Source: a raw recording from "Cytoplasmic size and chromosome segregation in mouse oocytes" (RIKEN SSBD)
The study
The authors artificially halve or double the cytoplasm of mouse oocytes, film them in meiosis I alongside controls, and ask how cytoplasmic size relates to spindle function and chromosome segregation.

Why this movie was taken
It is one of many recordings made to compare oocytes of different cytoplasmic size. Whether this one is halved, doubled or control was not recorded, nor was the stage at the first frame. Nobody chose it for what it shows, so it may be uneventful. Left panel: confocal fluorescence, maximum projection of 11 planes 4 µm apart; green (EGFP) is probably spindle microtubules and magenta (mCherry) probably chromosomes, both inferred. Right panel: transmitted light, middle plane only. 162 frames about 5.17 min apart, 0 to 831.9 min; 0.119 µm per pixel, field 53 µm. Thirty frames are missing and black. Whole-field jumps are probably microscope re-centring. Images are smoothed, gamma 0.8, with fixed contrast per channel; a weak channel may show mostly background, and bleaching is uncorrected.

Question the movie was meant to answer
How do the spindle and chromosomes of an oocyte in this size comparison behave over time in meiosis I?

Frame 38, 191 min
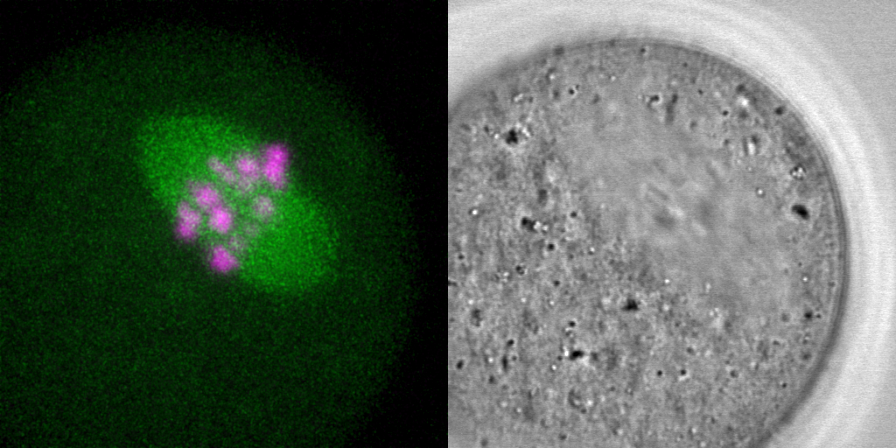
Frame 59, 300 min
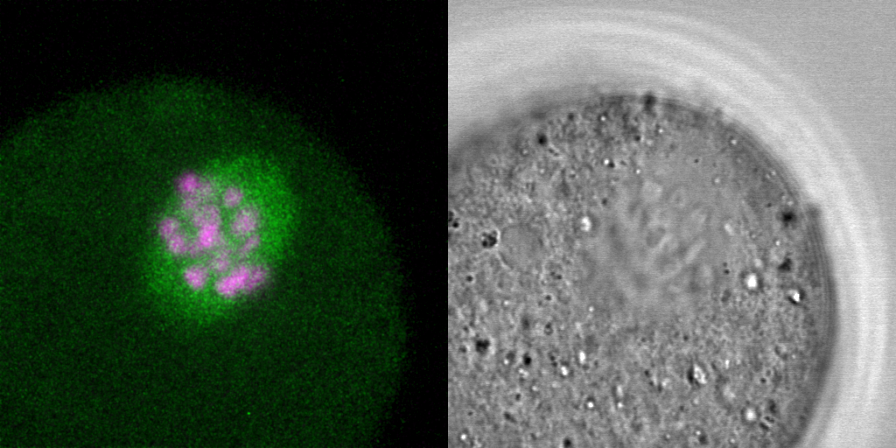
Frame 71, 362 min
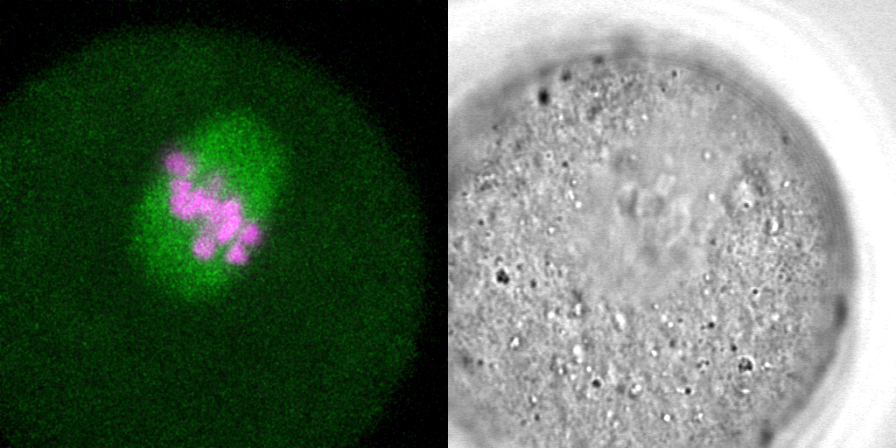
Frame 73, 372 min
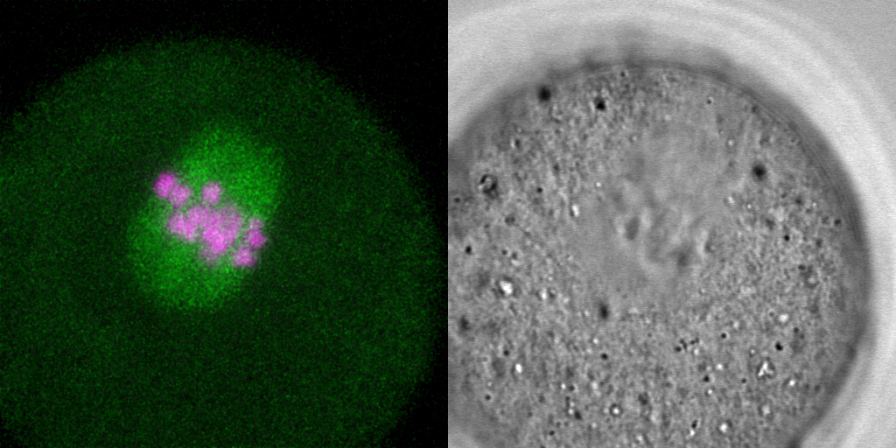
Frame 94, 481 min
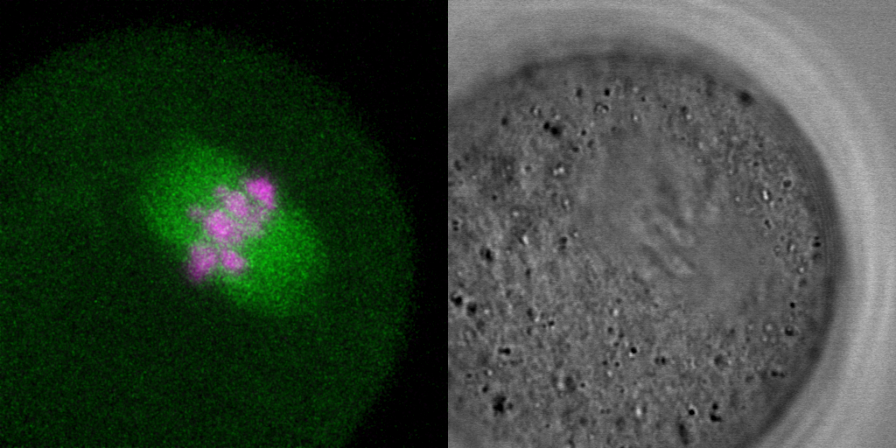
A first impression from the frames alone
The repeated spindle swings add up to one persistent turn in the same direction, roughly 250° in six hours. The notes treat the swings as separate events. Read in order, the projected axis turns the same way each time as displayed (anticlockwise): roughly 130-140° at 165-212 min, 210° at 258, 240° at 300, 245° at 362, 260° at 403, 275° at 450, 315° at 481, 335° at 496, 360° at 522 and about 385-390° at 553 min. These are eye estimates, each about 10° uncertain. Before 165 min the axis drifted slightly the other way, and the later post-anaphase tilt also breaks the trend. A randomly fluctuating spindle would be expected to reverse. A steady one-way turn suggests a persistent torque, either from cytoplasmic actin streaming or chiral cortical actomyosin, or from the whole oocyte rolling. The movie cannot separate these. The axis has no marked poles, so the direction depends on taking the shorter path between samples, and the stored image may be mirrored.

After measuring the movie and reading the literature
Egg spindle turns inside a non-turning cell
In one mouse egg cell, the image of the spindle that will separate the chromosomes turned by a net 250 degrees or so over six and a half hours, in bursts with many small reversals, while the surrounding cytoplasm, wherever it could be tracked, did not turn with it.

The first reader proposed that the swings of this meiosis I spindle add up to one persistent turn of about 250°. In this one oocyte of four the sum is about right; the persistence is not shown.

Two limits come first. Nothing here tests the cause: no actin was imaged and nothing was inhibited. And the decisive test, whether cytoplasm turns with the spindle, works on 40 of 60 steps carrying 149° of the net turn; the remaining 103° is untested.

The projected axis goes from 129° at 165 min to 381° at 552 min, anticlockwise as displayed. No step exceeds 26°, and the chromosome plate gives +235°, although matching chromosome images directly gives only +163°. Because the images are projections, tilt could inflate the angle; weighting for the largest plausible tilt leaves 181-235°. The path is uneven: 21 of 60 steps run backward, about 150° comes from two bursts, and 114 minutes yield 18°. A random-sign null allowing for the best window gives p of 0.0075-0.015, or 0.057 with long blocks. That is suggestive in a cell picked for this feature, not proof of a torque.

The first reader said the movie could not separate spindle turning from the oocyte rolling. Largely it can. The spindle centre stays in one sector of the cell, 7-12.5 µm off centre, until anaphase. With the spindle masked, granules rotate within 3° on 39 of 40 usable steps, including 10 of 11 usable swings of 14° or more; the cytoplasm follows with slope -0.02 (CI -0.14 to 0.08), or 0.06 (0.007 to 0.128) under a stricter cut. Injected rotations are recovered every time and distant frames give no match. A thin co-rotating shell is not excluded.

No other movie clearly repeats it. One spindle turned about 165° but also moved around its cell; in one, axis and chromosomes disagree; one was end-on. Handedness is therefore untested.

Best explanation, inferred: an eccentric spindle, not yet anchored, is nudged by random cytoskeletal forces. A sustained torque remains possible, about 20%.

The record's abstract does not mention turning; the paper could not be opened. The nearest opened paper says the opposite, that the mouse meiosis I spindle does not rotate in metaphase (PMC8077531). A migration model allows actin torque on the spindle (PMC6959240). This oocyte is small and probably halved, so it may not speak for normal ones. A count over the full set with 3D axes is needed.

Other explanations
1. Whole-oocyte in-plane rolling. Against: checks. About 3%; it could still contribute in the 20 untested steps.
2. Whole-oocyte roll about the line joining cell and spindle centres. Keeps the offset fixed, but winding the projection needs a strong z component and so in-plane granule rotation; not seen on usable steps. About 5%.
3. Sustained one-way torque (chiral cortex or streaming). For: net +252°, p about 0.01 for three of four block sizes. Against: 21 of 60 steps backward, a near-stall of 114 min, no one-step persistence, p 0.057 with long blocks, window noticed before testing, no clean repeat. About 20%.
4. Co-rotating shell of cytoplasm. The ring around the spindle gives +1.5° against +24° of axis, on only 17 good steps. A thin shell is not excluded.
5. 3D tumbling seen in projection as the main cause. It distorts single swings (frames 48-66), but tilt weighting leaves 181-235°. About 8%.
6. Segmentation or unwrapping error. Against: plate +235°, steps of 26° or less. For: chromosome match only +163°. About 5%.
7. Manipulation, reporter or light effect freeing the spindle. Not testable.

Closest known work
Nearest opened: PMC8077531 (passages), Myosin-X in mouse oocytes. Its Discussion says the mouse meiosis I spindle 'does not undergo oscillatory movements or rotation during metaphase' and migrates straight along its long axis, citing Verlhac 2000. Same organism and stage, opposite statement. Left as new: one probably halved oocyte in which the metaphase I spindle reorients by a large net angle without the tracked cytoplasm.
PMC6959240 (opened, passages): migration model with actin-driven torque, spindle angle and rotational drag; no long turn in the passages read.
PMC8448345 (opened, passages): stochastic spindle rotation in mouse oocytes, but in meiosis II after activation.
PMC6168559 (opened, passages): mentions a disputed 90° rotation after anaphase in MI; later stage.
PMC7125192 (opened; the words searched for rotation and spindle orientation were absent). PMC7253481 (opened; only the author list matched).
PMC9235856, PMC6120957 (not opened, abstracts only): torque and twist about the long axis of mitotic spindles, not turning of the axis.

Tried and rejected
Steady one-way turning: 21 of 60 steps backward. Whole-cell in-plane rolling: spindle offset and granules. Fixed optical pattern as the source of zero rotation: far-pair and injected controls. Spindle area itself biasing the granule match: masked and repeated, same result. Long-way-round swing at 227-242 min: two missing frames, 18° change. Opposite handedness in other2: first accepted, then withdrawn, because the chromosome match (-14°) does not support the axis (-115°). Apparent turns of hundreds of degrees in end-on stretches of other3 and other4: discarded, not supported by the chromosome match.

